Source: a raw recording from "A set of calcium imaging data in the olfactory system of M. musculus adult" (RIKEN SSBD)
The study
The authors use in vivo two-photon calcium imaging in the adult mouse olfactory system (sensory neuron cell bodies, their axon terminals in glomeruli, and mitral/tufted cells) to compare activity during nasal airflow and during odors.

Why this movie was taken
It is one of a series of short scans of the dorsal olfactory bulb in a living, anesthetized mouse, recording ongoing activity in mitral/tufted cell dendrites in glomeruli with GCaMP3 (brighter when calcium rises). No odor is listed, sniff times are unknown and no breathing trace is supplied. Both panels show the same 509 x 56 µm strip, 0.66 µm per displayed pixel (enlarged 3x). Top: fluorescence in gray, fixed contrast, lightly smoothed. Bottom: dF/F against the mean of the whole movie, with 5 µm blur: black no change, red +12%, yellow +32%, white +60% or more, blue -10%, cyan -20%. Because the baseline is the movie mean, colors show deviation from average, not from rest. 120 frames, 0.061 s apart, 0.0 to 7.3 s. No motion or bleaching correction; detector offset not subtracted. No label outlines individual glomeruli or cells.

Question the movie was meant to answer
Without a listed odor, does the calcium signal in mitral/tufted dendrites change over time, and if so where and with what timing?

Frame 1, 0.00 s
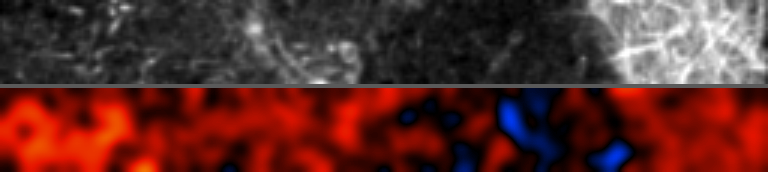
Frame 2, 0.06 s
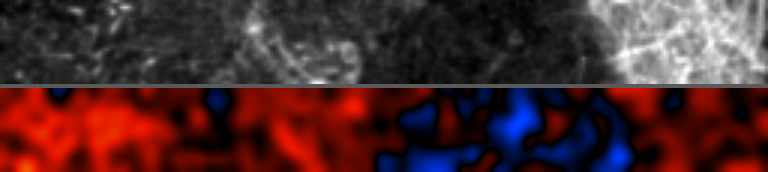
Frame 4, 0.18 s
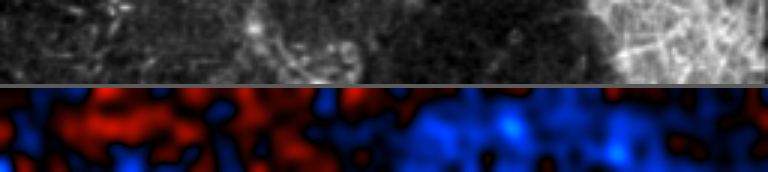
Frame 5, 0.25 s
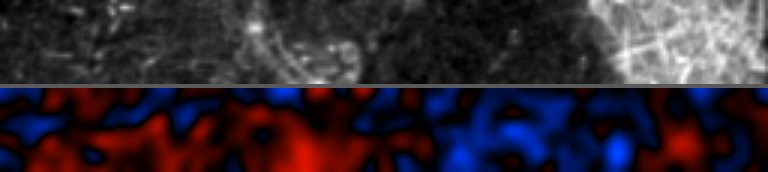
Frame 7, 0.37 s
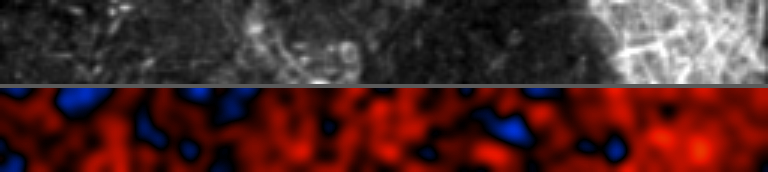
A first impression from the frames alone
Odor-free 2.7 Hz calcium cycle in a whole glomerular tuft. Seen: the tuft alternates between about 4-6% above and 4-7% below its movie average about 20 times, with peaks about 0.37 s apart. Nearly the whole tuft participates, and dendrites hold their place and sharpness. Known: anesthetized rodents breathe at 2-4 Hz and tufted cells can lock to sniffs without odor. Inference: airflow-driven sensory input is the likeliest pacemaker. Intrinsic external tufted bursting or breathing-linked axial motion remain possible. The rhythm persists at similar size while the mean level wanders, so the phasic drive seems separable from the tonic level.

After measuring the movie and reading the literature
Breathing-rate calcium rhythm in a glomerulus without listed odor
In a mouse under anesthesia with no odor listed, the signal from a bright dendritic tuft in the olfactory bulb rises and falls about 2.7 times a second, probably calcium following each breath, as already known for this brain region, although breathing was not recorded.

What cannot be tested comes first. No breathing trace, red label or nasal block comes with this movie, so the pacemaker is inferred.

Mitral and tufted cells send dendrites into glomeruli, where they receive input from sensory neurons in the nose. In this anesthetized mouse, with no odor listed, one bright tuft brightens and dims 2.7 times a second for 7.3 s. The best frequency is 2.69 Hz, explaining 66% of the detrended variance, with 19 peaks 0.371 ± 0.038 s apart. All 15 tiles of the tuft take part. Cycle size stays at 3.8-5.0% in 10 blocks while the mean moves by several percent. The observation stands.

It needs narrowing. In 15 of 16 columns of the strip the strongest rhythm above 1.5 Hz is near 2.7 Hz, though only at 1.5-2% in the areas measured outside the tuft. A very small sideways shift also follows it, R2 0.20 here and 0.42 in movie 80. Breathing therefore may well move the tissue slightly. Removing the measured shift and sharpness still leaves 4.08 of 4.22% in the tuft, but these measures do not fully capture axial motion.

Movie 80 repeats the rhythm, probably in the same tuft. Movie 53 is the one independent field. Two adjacent areas there, probably two glomeruli, cycle at 2.75-2.76 Hz, 93-103 degrees apart in matched rows, while the left region is flat. Laser flicker or simple rigid movement alone would not be expected to give that, but it is a single pair. Shared rates and phase locking of 0.97 make independent tufted bursting unlikely.

A top-to-bottom phase gradient of 28-51 ms in five of five areas fits raster-scan delay within a 61 ms frame, not a wave.

The interval is close to the 0.412 s anesthetized sniff interval in PMC7378796. I put 85% on breathing-locked neural calcium as the main source and 70% on nasal airflow as its main drive. Airflow mechanics and ambient odor cannot be separated. The separation of fast drive from slow level is only suggested.

The display did not make the rhythm: gray and dF/F traces agree, every frame was used, and none repeats.

Nothing is new in kind. PMC7378796 shows odor-free sniff locking in glomerular sensory terminals and tufted cells, PMC3610170 shows it in mitral/tufted populations, and PMC3432043 shows it in rat cells. The record says strips were scanned to follow single sniff cycles. The presumed source, Iwata and colleagues 2017, could not be opened. What is left is one more example, in a GCaMP3 tuft.

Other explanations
1. Breathing-linked axial motion as main cause in the main movie: about 10%; as a minor contributor: likely. For: 15 of 16 columns share the rate, nearly one phase, small cycling shift. Against: modulation positive at 100% of tuft pixels, little gradient or blur term, 97% of amplitude left after regression, 100-degree offset in movie 53. In-plane proxies do not fully measure axial motion; the decisive red-label test cannot be run.
2. Intrinsic external tufted bursting without breathing: about 3%. For: known intrinsic bursters (established knowledge). Against: rates within 0.07 Hz across areas and movies, locking 0.97 and 0.96 within two pairs.
3. Laser, detector or display fluctuation: about 1%. Against: flat areas and different phases in movie 53.
4. Heartbeat: about 1%. Needs aliasing from about 13.7 Hz or a wrong time base; the record says most strips were scanned at about 28 Hz, which would give about 4.6 Hz, but this file is listed at 16.4 Hz.
5. Ambient odor rather than airflow mechanics: not separable here.

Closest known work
Nearest: PMC7378796 (opened, passages): two-photon GCaMP6f, anesthetized and awake mice, no odor; OSN terminals in glomeruli and tufted cells lock to recorded sniffs with varied phase; anesthetized interval 411.6 ms. Same phenomenon; differs in indicator, recorded breathing, and terminals/somata rather than M/T tufts. Left as new: nothing in kind, only another example in a GCaMP3 tuft.
PMC3610170 (opened, passages): GCaMP2 M/T population activity shows breathing modulation without odor, attributed to airflow; slower anesthetized breathing, 0.79 Hz.
PMC3432043 (opened, passages): anesthetized rats without odor; 12 of 36 M/T cells oscillate at 1.91 Hz, r 0.96 with respiratory rate; intracellular.
PMC6597857 (opened, passages): inhalation-linked activity with clean air in all bulb cell types but under 10%; artificial 0.25 Hz inhalation.
PMC13116878 (opened, passages): plugging a nostril lowers basal glomerular calcium; awake, basal level.
PMC5179112 (abstract only): bulb activity synchronizes with respiration without odor.

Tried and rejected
Could processing produce it? dF/F against the movie mean and 5 µm blur do not act across time frame by frame, and the gray panel shows the same trace (r 1.0); averaging over the tuft improves signal to noise but cannot make a narrow 2.7 Hz line; all 120 frames were used and no repeated frames were found in 3 of 3 strip movies. The line enters 9 of 16 columns in movie 53, so some dim columns may only carry weak or scattered signal. Colors are deviations from the mean, so percentages are not from rest, and the unsubtracted detector offset reduces them.
Also rejected: saturation (0.6%); travelling wave (lower rows lead by 28-51 ms in 5 of 5 ROIs, the direction and size expected from scan delay within 61 ms; movie 80 tuft at 28 ms fits less well). Gray-panel percentages in dim areas not trusted because of the black level.
Adverse check of the test itself: the AR(1) test also called a weak 3.85 Hz peak significant in the left area of movie 53 (R2 0.16; dF/F 0.5%), so it is used only for the large effects.
Not runnable: respiration trace, red label, naris block, tracheal bypass.

